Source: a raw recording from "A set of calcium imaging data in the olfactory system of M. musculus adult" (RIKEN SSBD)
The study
Two-photon GCaMP imaging in living adult mice of olfactory sensory neurons and of mitral/tufted cell dendrites in olfactory bulb glomeruli, with controlled nasal airflow and odors. Series vary airflow rate, odor, dilution, and periodic versus continuous airflow.

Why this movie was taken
It is one trial of many. The mouse is tracheotomized; mitral/tufted cells (dendrites in glomeruli, inferred) carry GCaMP3, brighter when calcium rises. Odor: valeraldehyde 1:100 (inferred from a file label) for 12 s, with artificial sniffing, one cycle per 0.6 s (inferred). Stimulus times are not recorded; onset near 55 s is inferred from sampled trials of the series, which would put the end near 67 s. Both panels show the same 306 x 24 µm strip, 0.66 µm per pixel. Top: fluorescence, gray, lightly smoothed. Bottom: dF/F against the mean of 48-53 s, blurred by 4 µm: black no change, red +30%, yellow +80%, white +150% or more (clipped), blue -25%, cyan -50%. 288 frames, 0.097 s apart, each the mean of 3 scans, cover 48.0-75.9 s of an 81 s recording. There is no motion or bleaching correction, so shifts or focus changes can mimic signal. No structures are labelled.

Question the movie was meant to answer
Does calcium in this strip change around the odor exposure and, if so, where, when, in which direction, and with any relation to the sniff cycle?

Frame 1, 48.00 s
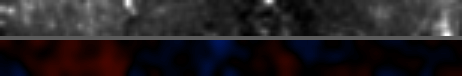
Mitral and tufted cells, the output neurons of the olfactory bulb, each send a primary dendrite into a glomerulus, where its tuft receives glutamate from sensory axons that generally share one odorant receptor. Sister cells of a glomerulus therefore tend to respond together, while periglomerular and short-axon cells shape or suppress them. Dendritic depolarization and spikes admit calcium, which GCaMP3 reports with a rise of tens to hundreds of milliseconds and a slower decay, so activity at each 0.6 s sniff may partly blur together. Because the tracheotomy separates breathing from nasal airflow, the experimenter sets the sniffing, and the trial asks which dendrites valeraldehyde excites or inhibits, and whether they follow the sniff.

The odor is presumably still about 7 s away, and the network is near rest. A stretch of brighter, textured neuropil roughly 85 µm long, about the width of a glomerulus, probably contains a dense dendritic tuft; compact bright spots may be somata or thick dendrites. Calcium in that stretch sits slightly above its 48–53 s mean, and elsewhere it scatters weakly around it. The shared elevation, ending near the neuropil's edge, hints at ongoing or airflow-driven activity in one glomerulus, but early bleaching or a focus shift could also produce it.

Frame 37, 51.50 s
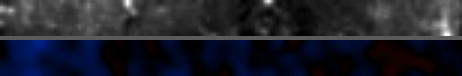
The presumed glomerular tuft is already following a fast, regular rhythm before the expected odor, probably because each artificial inhalation drives its sensory axons. From 48.0 to 51.5 s its mitral and tufted dendrites pass through six cycles about 0.6 s apart, as one unit, swinging from roughly 8% below their mean to 5–10% above it. The 51.5 s moment, about 6% below, lies just after a trough and is no lasting loss. The period matches the inferred 0.6 s sniff and barely varies, as expected from a machine-set airflow.

In other mice, olfactory sensory neurons lock to airflow without added odor, partly through mechanosensation (PMC7378796), and only some glomeruli show it strongly (PMC13116878). That fits here: other dendrites ripple by only 1–2%, those just beyond the bright process with the opposite sign. Trace odor in the air stream is another possible source. Such confinement argues against bleaching or strip-wide movement, and no sideways shift accompanies the cycles; a depth pulsation limited to the tuft is unlikely, though not excluded.

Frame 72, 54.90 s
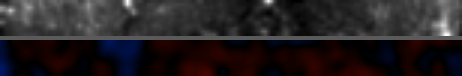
The tuft's mitral and tufted dendrites keep their sniff-spaced resting rhythm, unchanged in size or timing, so the network appears still to be receiving airflow rather than odor. Highs of about 3–9% above the mean and lows of about 8–10% below it alternate every 0.6 s from 51.7 to 54.7 s, keeping the phase seen earlier. There is therefore no sustained low from which the tuft recovers.

The dimmer neuropil beyond the bright process drifts more slowly, from roughly 4% below its mean near 53–54 s to about 3% above at 54.3 s, back to the mean, then slightly up again. That is as small as its earlier wandering and may be spontaneous. The scattered rise across the strip at 54.90 s averages only 1–3%. At that moment the tuft sits about 2% above its mean when its rhythm should have carried it a few percent below. This could be the first hint of extra sensory drive, but one frame cannot establish it.

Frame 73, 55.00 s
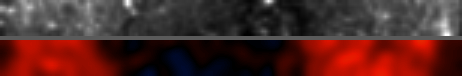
Mitral and tufted dendrites in two separate territories are now excited almost together, well beyond the first tuft's resting rhythm. Within one 0.1 s step, most of the presumed tuft jumps from near baseline to about 20% above it. So does a second stretch, about 90 µm long and some 120 µm away, probably another glomerulus, which reaches roughly 15–25%. Dendrites between them stay near baseline, and the bright process at the first tuft's edge barely changes.

Such abrupt, matched onsets suggest that sensory axons drove both groups in the same inhalation, with depolarization and spikes opening calcium channels. The timing fits valeraldehyde's inferred arrival and two receptor types responding to it. The first tuft's resting rhythm should be near its low point now, about 8% below the mean, so the new drive adds roughly 30% and arrives slightly before the rhythm's own upswing. The second stretch had almost no rhythm before, so its response cannot be a larger version of one. The quiet gap makes a simple focus shift unlikely.

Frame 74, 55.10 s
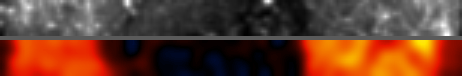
Calcium keeps climbing in both excited territories, and the second presumed glomerulus now pulls ahead. In about 0.1 s most of the first tuft goes from about 20% to 40% above baseline, less in its margin toward the bright process, while the second goes from about 20% to 50%, with patches near 60% or more. Its mitral and tufted dendrites may be receiving stronger sensory input, or simply have a lower resting fluorescence, which raises dF/F for the same added signal.

The active territories grow stronger but barely wider. Dendrites between them stay within a few percent of baseline, and the processes at the outer edges of both tufts respond much less. This confinement fits input arriving glomerulus by glomerulus, and further weakens a focus shift. The shallow lows in the gap never exceed about 5% and are no deeper than before, so they give no evidence of lateral inhibition. GCaMP3 rises slowly, so part of this climb may be the indicator catching up with activity already under way.

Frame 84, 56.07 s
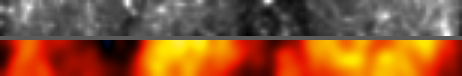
A third group of mitral and tufted dendrites, in the neuropil between the first two, joins about 0.3 s late. This stretch of about 65 µm, probably another glomerulus, steps to about 25% above baseline near 55.5 s, sags a little, then climbs from 55.8 s to roughly 45–80% at 56.07 s. The quiet gap therefore holds at least one slower responder.

The first tuft and second glomerulus surge twice together. The tuft's core reaches about 53% at 55.29 s, dips, peaks near 57% at 55.78 s and falls to about 30%, or 15–20% over much of it, by 56.07 s. The second goes from about 63% at 55.19 s through 44% to roughly 70–107%, then back to about 60%. The third group climbs as they fall. Each inhalation probably drives all three, with a longer delay for the third through receptor sensitivity, odor access or local inhibition.

The tuft's second surge comes about 0.15 s earlier than its resting rhythm would have peaked, suggesting that odor recruits its dendrites sooner in the sniff than air alone. Opposite, bounded changes argue strongly against a focus shift.

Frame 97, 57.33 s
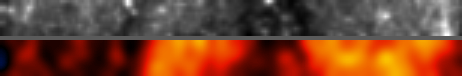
Valeraldehyde-driven calcium rises and falls with each sniff, with mitral and tufted dendrites of the presumed glomeruli following at two opposite phases. The first tuft and the second glomerulus peak together near 56.36 and 56.94 s and fall between, reaching lows at about 56.75 and 57.33 s. The third group does the reverse, dipping near 56.5 and 56.95–57.04 s and peaking at about 40–45% near 56.65 and 57.33 s. The spacing stays at the 0.6 s sniff, so these further cycles strengthen sniff coupling.

The first tuft is meanwhile losing drive: its highs fall from about 50% to 39%, and its lows from about 21% to 11%, perhaps through sensory adaptation or inhibition. Its peaks keep the earlier phase they gained with the odor. The second glomerulus holds highs near 85–90% and lows above 50%, probably because drive is strong and calcium and GCaMP3 do not decay fully before the next inhalation. The half-cycle lag, about 0.25–0.3 s, could reflect receptor latency or inhibition delaying the third group's firing.

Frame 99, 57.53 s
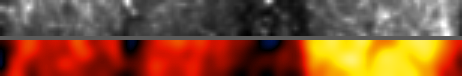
The next inhalation appears to re-excite the first tuft and the second glomerulus together, while the third group between them is already emptying of calcium. In 0.2 s, most of the first tuft's mitral and tufted dendrites climb from about 10% above baseline to 20–35%, and the second's from roughly 50% to 80%. Both begin within the same 0.1 s step and arrive about 0.6 s after their previous high at 56.94 s, adding another sniff-spaced cycle. The first tuft's core reaches about 26%, short of the 39% of its last peak and about half of the one before. Its response is therefore shrinking sniff by sniff, as adapting sensory axons or accumulating inhibition would produce.

The third group falls from roughly 45% to 26%. That is slow enough for calcium clearance and GCaMP3 decay after its drive ends, so active inhibition is possible but not required. Small lows at the bright process and a bright spot between glomeruli may be inhibition or slight movement.

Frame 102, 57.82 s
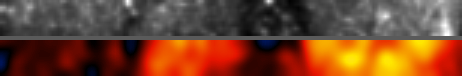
The presumed glomeruli trade places again: calcium drains from the first tuft and, slightly later, from the second glomerulus, while the third group between them is re-excited. Most of the first tuft's mitral and tufted dendrites fall from roughly 25–35% above baseline to below 10% in 0.3 s. The second holds near 80–90% until 57.62 s, then slips to about 50–80%. The third group bottoms near 20–25% at 57.62 s, about one sniff after its last trough, edges up, then jumps to about 40–50% by 57.82 s.

The third group's rise starts as the others empty, so it probably receives delayed sensory drive, or escapes inhibition recruited by early glomeruli; timing alone cannot choose. I partly blamed slow GCaMP3 decay for the second glomerulus never emptying, but the first tuft's quick fall suggests that prolonged firing, slower calcium clearance or a larger calcium load matters too.

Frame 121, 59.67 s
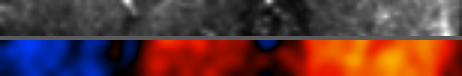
The mitral and tufted dendrites of the first tuft switch from excitation to suppression while valeraldehyde presumably continues. Their sniff-spaced highs sink from about 15% above baseline at 58.11 s to near zero at 58.7–58.8 s and about 5% below at 59.37 s. The lows deepen to about 16% below by 59.67 s, beyond the 8–10% lows of the resting rhythm. This continues the steady sniff-by-sniff decline.

Adapting sensory axons could shrink each response. Falling below rest suggests either added inhibition, perhaps from periglomerular or short-axon cells, or loss of the airflow drive that paced this tuft before the odor. In other recordings, suppressed glomeruli nearly always lost glutamate input as well (PMC8059884), which favours lost drive without proving it here. A remaining ripple implies that some rhythmic input survives.

The second glomerulus still reaches about 75–80% at those highs, with lows near 50%, and the third group keeps its opposite phase as its highs fall from about 45% to 20%. Landmarks are nearly in place and the changes differ by territory, so strip-wide bleaching or a simple focus shift is unlikely.

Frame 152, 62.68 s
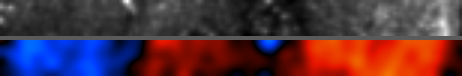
Valeraldehyde presumably still drives two glomeruli while the first tuft sinks deeper into suppression. Its mitral and tufted dendrites go from about 16% to about 23% below rest by 62.68 s, and up to 28% in the brightest parts. Their sniff ripple shrinks almost to nothing in the core, while a ripple of a few percent survives in the margin toward the bright process. Losing the airflow rhythm together with calcium suggests that resting sensory drive has failed, although sustained periglomerular or short-axon inhibition could silence both.

The second glomerulus still responds to every sniff, with highs easing from about 73% to 62% and lows from about 44% to 34%. The decline could be sensory adaptation, inhibition or a smaller calcium load. The third group keeps the opposite phase, with highs near 20–25% and one stronger cycle, about 34%, at 62.10 s, before a weak one.

The bright spot between glomeruli also dims to about 20% below. The strip has begun to creep sideways by about 0.2 µm, so slight displacement may explain this better than a suppressed cell.

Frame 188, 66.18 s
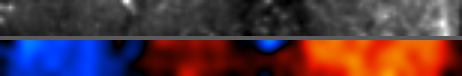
Valeraldehyde responses continue in a divided state: the second glomerulus is excited at every sniff, the first tuft stays suppressed, and the third group is weakly active. The second glomerulus's mitral and tufted dendrites still swing between about 30–35% and 55–63% above baseline every 0.6 s. Their highs slip only from about 62% to 56%, so sensory axons remain effective and adaptation is now slow.

The third group keeps its opposite phase but falters, with highs of only about 10–14% through 65.2 s before one recovers to 20% at 65.69 s. Such waxing and waning, while the second glomerulus stays regular, points to local input or inhibition rather than a failing airflow.

The first tuft's core holds at about 23–25% below rest, with no measurable sniff rhythm; its margin keeps a ripple of 1–2%. The near-plateau fits sustained inhibition or lost resting drive better than progressive bleaching. The strip has now crept about 0.5 µm sideways, and the dark spot between glomeruli deepens alongside that shift, so displacement remains a likely cause there.

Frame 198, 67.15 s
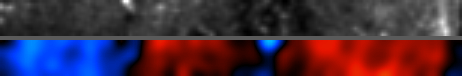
The second glomerulus appears to miss a sniff-driven excitation, a possible first sign that valeraldehyde is leaving. Its mitral and tufted dendrites dip to about 30% above baseline at 66.37 s, refill to about 54% by 66.57–66.66 s, then drain to below 30% at 66.96 s. One sniff after its previous rebound it should be refilling, yet at 67.15 s it has sunk to about 22%. The third group still peaks on schedule, at about 20–23% near 66.37 and 66.96 s, then falls.

Loss of odor-driven sensory input would fit the inferred end near 67 s, with the third group's last peak reflecting its later phase; one late or weak cycle could look similar. The second glomerulus's last peak is well below the roughly 90% of its early sniffs, after a gradual decline, so adaptation or inhibition had weakened the response before it stopped.

The first tuft stays about 26% below rest, so its suppression has not yet lifted.

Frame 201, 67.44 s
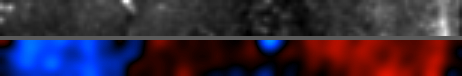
Mitral and tufted dendrites of both excited glomeruli now lose calcium together, breaking the opposite rhythm they have kept since early in the response. The second glomerulus passes its expected peak near 67.25 s without refilling, sinking from about 20–30% above baseline to 15–20%, where it nearly levels off. The third group, due to be climbing again by 67.44 s, instead drains from roughly 15–25% to below 10%, close to rest.

The second glomerulus's missed cycle therefore no longer looks merely late. Failure in both phases points to a shared upstream cause, most simply valeraldehyde leaving the nose so that sensory axons stop driving them; a change in airflow could look similar. The remaining signal is probably calcium clearance and GCaMP3 decay.

The first tuft stays 25–30% below rest, as does the spot between glomeruli. Suppression thus outlasts the excitation's collapse so far, perhaps through lingering inhibition, slow recovery of resting drive or, partly, a depth offset; 0.3 s is too short to choose.

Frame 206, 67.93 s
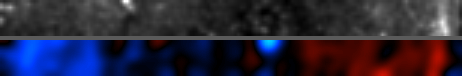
The odor-driven sniff rhythm has now failed in both excited glomeruli, which probably means valeraldehyde no longer drives their sensory axons. The third group passes its expected peak near 67.55 s without refilling, and its mitral and tufted dendrites drain from about 5% above baseline to slightly below rest by 67.93 s. That small undershoot is within the earlier background drift. The second glomerulus misses another peak, due near 67.8 s, and falls from about 16% to 9%.

This tail is shallow because little calcium signal is left: since 66.7 s the whole fall follows roughly one decay, with a time constant near 0.6 s. Between sniffs the signal fell at a similar relative rate. Calcium clearance and GCaMP3 decay can therefore explain it, without residual firing.

The first tuft begins to lift from its suppression, its core going from about 25% to 21% below rest and its margin beside the bright process from about 19% to 13%, in the last few tenths of a second. The change is small. The dark spot between glomeruli dips further, so slight drift remains possible.

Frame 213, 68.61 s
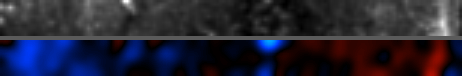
The first tuft's suppression is lifting, in its margin and core together, while the excited glomeruli stay quiet. The margin nearest the bright process stays about 10–12% below rest until 68.5 s, then its mitral and tufted dendrites step to about 5% below, near rest in places, by 68.61 s. The core holds about 19–20% below over the same time, then reaches about 16%. The margin was never as deeply suppressed as the core, so it simply starts closer to rest. The final step rests on one frame.

With valeraldehyde presumably gone, returning resting sensory drive, or fading periglomerular or short-axon inhibition, could each restore calcium. The shared step suggests one input reaching the whole tuft.

The second glomerulus eases from about 9% to 5%, except for a strip near 15% at its far edge, and the third group stays near rest. Neither shows a sniff-sized wave over more than one cycle, strengthening the case that odor drive has ended. The persistent strip and dark spot accompany a sideways displacement of about 0.6 µm.

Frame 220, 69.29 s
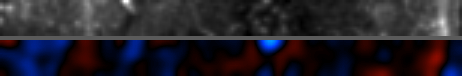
The first tuft's suppression keeps lifting, and the recovery comes in steps about one sniff apart. Its mitral and tufted dendrites reach a first high near 68.8 s, with the core about 11% and the margin about 2% below rest. They slip back to about 15% and 5% below at 69.0 s, then rise to about 6% below and 2% above by 69.29 s. Core and margin move together.

The two highs are about 0.5 s apart on a rising baseline, so this could be the resting sniff rhythm returning. Airflow-driven sensory input would restore both the waves and the mean calcium, while fading periglomerular or short-axon inhibition could let it through. One cycle cannot choose between them.

The second glomerulus sinks to about 2% above rest, and the third group stays within a few percent of rest, neither with a matching wave. The strip at the second's far edge remains slightly raised and the dark spot stays low, and both probably reflect the sideways displacement.

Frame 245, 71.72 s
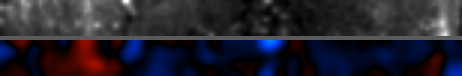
The first tuft's mitral and tufted dendrites recover their sniff rhythm as their calcium returns toward rest. Highs follow near 69.3, 69.9, 70.5, 71.1 and 71.7 s, 0.6 s apart. The core swings between roughly 5–10% below rest and 0–3% above, and the region toward the bright process between about rest and 6–9% above. The swing is about half the pre-odor one.

Five regular highs support returning airflow-driven sensory input better than inhibition fading smoothly. Rhythm and mean calcium were lost together and recover together, as expected if resting drive sets both. The highs fall about a third of a cycle, or 0.2 s, later than the pre-odor rhythm would predict, so the tuft now answers later in the sniff, perhaps while its input is still recovering, unless the airflow's timing changed.

The second glomerulus ends near rest and the third group a few percent below, with no comparable wave, so strip-wide movement is unlikely. The tuft has recovered while the sideways displacement and the dark spot persist, so that displacement did not cause its suppression.

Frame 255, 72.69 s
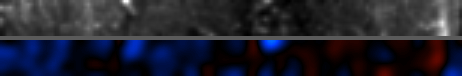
The first tuft's mitral and tufted dendrites keep their sniff rhythm, showing that rhythmic input continues without apparent valeraldehyde drive. From a high at 71.72 s, with the core about 3% and the region toward the bright process about 9% above rest, calcium dips near 71.9–72.0 s. It rebuilds to about 4% and 8% by 72.3–72.4 s, then drains to about 7% below and near rest by 72.69 s.

The two highs are 0.6 s apart, extending the regular series, with the same late phase as the preceding cycles. This favours returning airflow-driven sensory input over smoothly fading inhibition. The swing of about 10% across the last half cycle is still less than the resting swings before the odor, so the tuft's drive may be only partly restored.

The second glomerulus and third group stay within a few percent of rest without a comparable wave, which argues against strip-wide movement. The dark spot varies out of step with the tuft, as expected of local displacement rather than a shared input.

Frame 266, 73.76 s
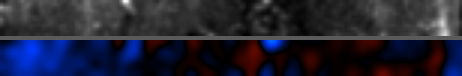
The first tuft's sniff rhythm weakens as its calcium slides downward again. Highs near 72.98 and 73.5 s are still about one sniff apart, but the core's fall from about 2% to 7% below rest, and its low near 73.3 s reaches about 10% below. The region toward the bright process follows from about 3% to 1% above rest at those highs. The phase remains that of the preceding cycles, so the mitral and tufted dendrites probably still receive airflow-driven input, but less of it.

By 73.76 s the core averages about 16% below rest and its lowest parts just over 20%, less deep than the 25% average late in the odor. A lapse in resting sensory drive would shrink rhythm and mean together; renewed inhibition or a depth change could also contribute, and this last drop covers only two or three frames.

The second glomerulus and third group stay within a few percent of rest, so the change is local to the tuft. A raised patch beside the dark spot suggests slight tissue displacement there rather than suppression of a cell.

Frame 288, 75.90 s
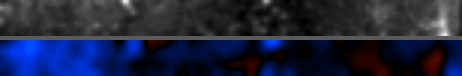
The first tuft's mitral and tufted dendrites settle into low calcium about 7 to 9 s after valeraldehyde presumably left, and their sniff rhythm all but disappears. Their core stays about 12–20% below rest, and the region toward the bright process slides from about 6% to 13% below. Any remaining ripple is about 1%, barely above the frame-to-frame flicker, so this is a slower decline than the sniff.

As during the odor, low calcium and a missing rhythm go together. That points to a loss of resting airflow drive, though periglomerular inhibition could silence both. The second glomerulus stays at rest and the third group only about 3% below, which makes strip-wide bleaching an unlikely cause. A depth change within the tuft remains possible.

The suppression during the odor was deeper, about 25% in the core, and began as the excitation faded. A substantial low without apparent odor nevertheless means that this tuft's resting drive can lapse on its own, so the odor dependence of its suppression remains uncertain. The two sniff-coupled excitations, which did not return, are the firmer result.

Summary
Mitral and tufted cells collect sensory input through dendritic tufts in glomeruli, and GCaMP3 reports their depolarization and spiking as slowly decaying calcium. From 48 to 54.9 s the first tuft already followed a 0.60 s rhythm, about 8% either side of its mean, probably driven by airflow, while the rest of the strip was nearly quiet. At 55.0 s, near valeraldehyde's inferred onset, the first tuft and second presumed glomerulus were excited within one 0.1 s step. The third group between them followed about 0.3 s later, reaching roughly 45–80% at 56.07 s. All three then cycled every 0.6 s, the third roughly opposite the others. The first tuft's peaks shrank sniff by sniff from 57% at 55.78 s; from about 58.4 s it fell below rest and its core lost its rhythm, holding 23–26% below rest from 62.68 to 67.5 s. The second glomerulus stayed excited, its peaks declining from about 90% to 54%, and the third group weakened irregularly. From about 67.2 s both excited groups missed expected peaks and decayed with a time constant of about half a second, probably because odor drive ended. The first tuft neared rest with its rhythm restored at about 69–73.5 s, then was low and almost arrhythmic again by 75.90 s.

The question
The movie answers where, when and in which direction calcium changes, and shows a clear relation to the sniff period; causes are less clear. Two dendritic territories rise from about 55.0 and 55.3–55.4 s (56.07 s shows both) and are near rest by about 69 s. The first tuft rises, then falls below rest (62.68 s). The second and third territories cycle at the sniff period from 55.2 s until about 67 s, and the first tuft does so before the odor and again after it. Its peaks come about 0.13 s earlier in the cycle during early odor than before, and about 0.2 s later than before once the rhythm returns. Airflow was not recorded, so true phase is unknown. Odor timing is inferred and there is no odor-free trial. The strip creeps about 0.6 µm sideways after about 60 s, which probably explains the dark spot and the raised far edge, but not the tuft's suppression, which lifts while the displacement persists. The low at 75.90 s leaves that suppression's odor dependence uncertain.

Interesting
First, neighbouring groups fire at roughly opposite sniff phases, about 0.3 s apart. Latency could help encode odor identity, through receptor sensitivity or local inhibition. The offset is clear over some twenty sniffs; its cause is not. Record airflow, vary concentration and sniff rate, and image sensory axon terminals in the same glomeruli.

Second, the first tuft switches from excitation to suppression within about 4 s and loses its resting rhythm at the same time. Periglomerular or short-axon inhibition could build up, or sensory drive could fade. In other mice, suppressed mitral and tufted dendrites nearly always lost glutamate input too (PMC8059884), which favours fading drive. The switch is clear; its mechanism, and how much focus contributes, are not. Repeat with blank trials and a calcium-insensitive reference label, image glutamate on the same dendrites, then silence those interneurons or block GABA receptors.

Third, one tuft is paced at the sniff period without apparent odor, and valeraldehyde shifts it to an earlier phase. Airflow alone may drive its axons, partly mechanically, as reported elsewhere (PMC7378796), and only some glomeruli respond this way (PMC13116878). I am confident of the rhythm and of the early shift, less so of the airflow cause or of why the rhythm returns later in the cycle. Trace odor in the air stream, or a change in airflow timing, could contribute. Compare periodic, continuous and stopped clean airflow over many trials.

